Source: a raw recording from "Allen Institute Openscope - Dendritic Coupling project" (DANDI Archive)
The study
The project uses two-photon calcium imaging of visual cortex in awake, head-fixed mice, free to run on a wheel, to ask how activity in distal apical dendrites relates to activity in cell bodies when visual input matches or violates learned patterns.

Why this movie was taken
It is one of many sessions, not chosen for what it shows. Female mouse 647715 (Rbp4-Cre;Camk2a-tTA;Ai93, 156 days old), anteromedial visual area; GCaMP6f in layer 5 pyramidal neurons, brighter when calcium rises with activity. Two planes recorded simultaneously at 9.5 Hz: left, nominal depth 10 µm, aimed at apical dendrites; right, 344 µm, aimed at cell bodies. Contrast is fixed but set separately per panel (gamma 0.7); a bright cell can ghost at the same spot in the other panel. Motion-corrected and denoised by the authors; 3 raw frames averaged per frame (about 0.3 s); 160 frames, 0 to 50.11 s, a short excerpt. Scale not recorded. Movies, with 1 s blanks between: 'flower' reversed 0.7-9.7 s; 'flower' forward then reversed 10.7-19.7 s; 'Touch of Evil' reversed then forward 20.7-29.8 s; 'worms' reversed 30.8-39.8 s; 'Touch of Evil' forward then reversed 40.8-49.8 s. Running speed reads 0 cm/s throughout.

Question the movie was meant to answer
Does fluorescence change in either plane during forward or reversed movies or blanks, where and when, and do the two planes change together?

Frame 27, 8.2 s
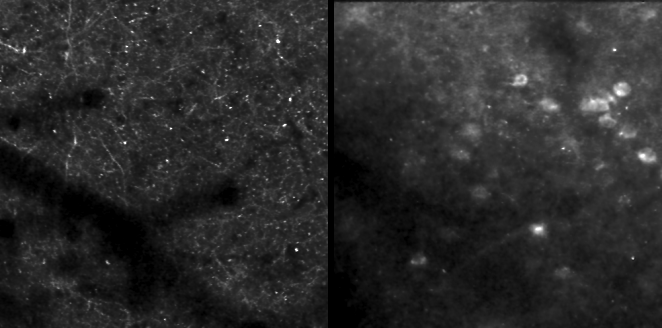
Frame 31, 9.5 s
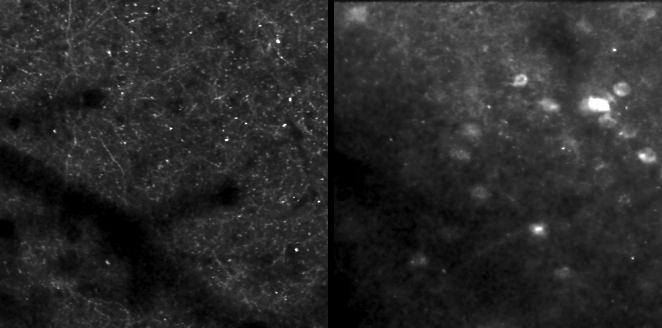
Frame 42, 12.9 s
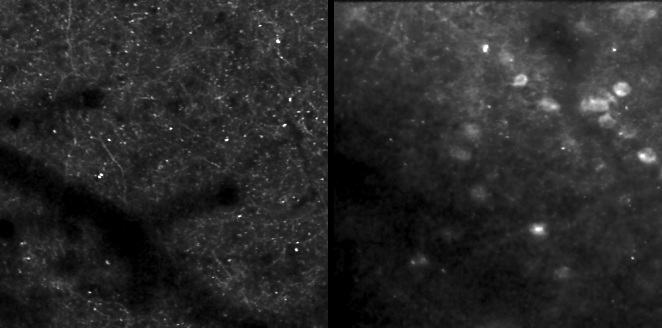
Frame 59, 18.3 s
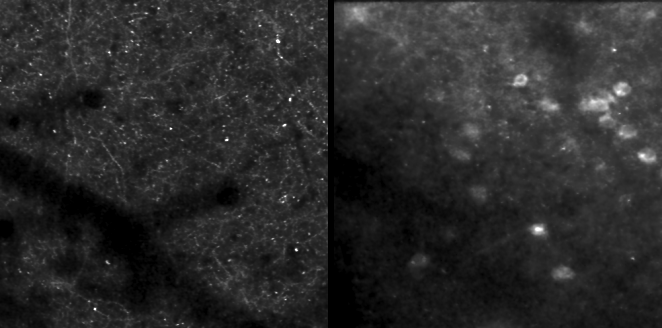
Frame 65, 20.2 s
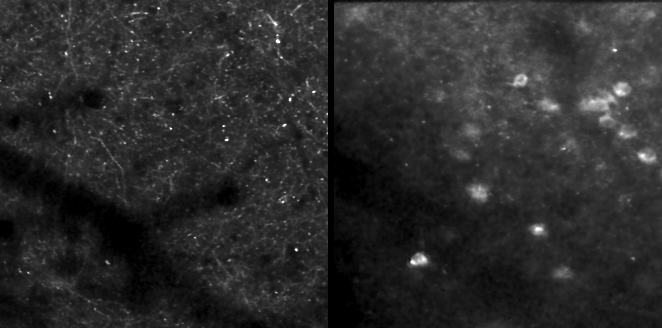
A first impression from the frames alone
The broadest co-activations recur about every 10 s, near 7.7-7.8 s after onset of three different movies. Seen: the wide deep haze with tuft branches peaks near 8.5 s. Three separated somata plus superficial segments are up at 18.3-18.6 s. Two somata, the vessel branch and weaker haze are up at 28.4-28.7 s. A modest single-cell rise follows at 38.4-38.8 s, and nothing comparable occurs at 48.5 s, though a far-corner haze appears earlier, at 47.3 s. From the listed onsets (0.7, 10.7, 20.7, 30.8 s), the first three fall at nearly the same delay although movie and direction order differ. Inference: a trial-locked internal signal (anticipation of the end, slow arousal) or a roughly 0.1 Hz rhythm (arousal, vasomotion) that happens to match the movie period. The apparent weakening over trials could be adaptation. With three clear cases picked by eye, chance is a real alternative.

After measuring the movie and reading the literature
Bursts ten seconds apart are probably coincidence
In this short brain recording three of five film clips had a burst of activity nearly eight seconds in, mostly in different cells, but the last two had none and four other recordings did not reliably repeat it, so chance is the best, though unproven, explanation.

The tests that would settle this, averaging the whole session and comparing with pupil size or grey screen, could not be run. What follows rests on five trials here and 18 elsewhere.

Layer 5 neurons in a resting mouse watching films fire sparsely. The first reader noticed three larger bursts about 10 s apart, each nearly 8 s into a different presentation, and proposed anticipation, arousal or a 0.1 Hz rhythm.

The bursts are real, but counted fairly they reach the clip's top tenth in 3 of 5 trials in the deep plane and 2 of 5 in the superficial plane. Image shifts stay at or below 0.15 px. 'Broadest' depends on the measure: more deep spots are active at 30-31.5 s, and the superficial plane is ordinary at 18.5 s. Trials four and five have nothing at this delay.

Mostly different cells take part. Deep overlaps are one or two spots. The first and third bursts share five superficial segments that rise with one deep spot; I infer one neuron or a small group, consistent with known soma-tuft coupling, though crosstalk may contribute.

Is the timing beyond chance? Evidence for: in the reader's window, rotation gives p=0.001-0.06 and whole-trace shifting 0.031-0.19, and dropping any trial but the first leaves p below 0.05. Evidence against: the window came from these data; with any delay allowed, only deep area stays below 0.05 (p=0.038, uncorrected) and five other measures do not; dropping trial one gives 0.07-0.13.

Elsewhere, the window holds a top-tenth frame in 3 of 18 trials superficially (2.6 expected) and 2 of 18 deep (3.0 expected). A burst planted in 40% of trials would be found about 80% of the time, in 20% only about 40%, so a frequent effect is unlikely and a rare one is not excluded. A late superficial lean (p=0.076) and several unadjusted single-movie values of 0.03-0.05 go against me. The same mouse with similar clips on another day shows no consistent peak.

A slow vascular rhythm finds little support: the vessel's shadow width has 4% of its power at 0.1 Hz and does not follow activity, though the measure is rough. The calcium mean does have 28% there, over only five cycles. Arousal is untested.

The best reading is coincidence, helped by one large event, selection by eye and a short excerpt (about 0.70, inferred). Shared film content in the two 'flower' trials comes next. No paper for this dataset was found; sparse movie episodes are already known in V1.

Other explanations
1. Response to film content (0.12). For: trials 1 and 2 both use 'flower', and a reversed second half could show similar frames at 7.7 s (inferred; clip construction not recorded); far-corner haze (25,11) is up at 8.5 and 18.3-18.6 s. Against: in 15984646, same mouse, window ranks (superficial/deep) for flower forward-then-reversed are 0.64/0.11 and Touch of Evil reversed-then-forward 0.70/0.57. One repeat each, three days later, field match unverified.
2. Slow arousal or vasomotion near 0.1 Hz (0.08). For: largest mean-signal bin at 0.099 Hz. Against: large-vessel shadow width has only 4% of power in that bin and does not follow active area (r 0.14 and 0.09, shift p 0.23 and 0.55) or mean brightness (r -0.23 and -0.15, p 0.45 and 0.37). Width is a rough proxy that haze can bias, and the best-lag r of -0.42 with superficial mean, at -3.5 s, was not tested for significance. Arousal itself is untested: no pupil data.
3. Anticipation of clip end (0.05). For: similar delays. Against: absent in trials 4-5 and at chance elsewhere.
4. Recording or processing artefact (0.05). Projection is not involved (single planes). Averaging 3 frames sets timing to about 0.3 s and cannot create 10-s spacing; the authors' denoising could spread signal among pixels. Crosstalk and haze can double-count: deep spot (79,149) lies under the bright branch (r 0.53) and deep (18,226) has same-spot r 0.42. The excerpt itself, five trials of a long session, could produce an apparent rhythm; that is part of the chance reading.

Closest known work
PMC8397750 (opened, passages) is nearest: mouse V1 neurons answer repeated movies in sparse, timed, gain-variable episodes. Same: sparse episodes during movies. Differs: V1 layer 2/3, one repeated clip, no shared late peak across clips. What would be new is only that shared late peak, which I do not find supported.
PMC6974354 (opened, passages): layer 5 soma and tuft transients are highly coupled. Same: explains a deep spot and superficial branch rising together. Differs: V1, gratings and darkness.
PMC10860604 (opened, passages): OpenScope pattern violations; same programme and Rbp4 line, different recordings and Gabor stimuli.
PMC11023696 (abstract only): vasomotion entrained by 0.25 Hz visual stimulation.
PMC8853659 (opened, no passages matched; abstract): pupil-linked arousal and population activity.

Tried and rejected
The first fold left out trial 5 because it ran past the clip end; it favoured the claim (any-phase p 0.014 deep mean, 0.033 deep area) and was replaced by the five-trial version. Mean brightness drifts, so it was detrended. ROI counts over-split a deep dendrite and haze near 30 s, so area, mean and count are all given. Spectra are not used as evidence of rhythm: 50 s holds five cycles. Rotation treats frames within a trial as circular; measures are correlated and uncorrected. Not possible here: full-session average, grey-screen or other-length trials, pupil correlation.

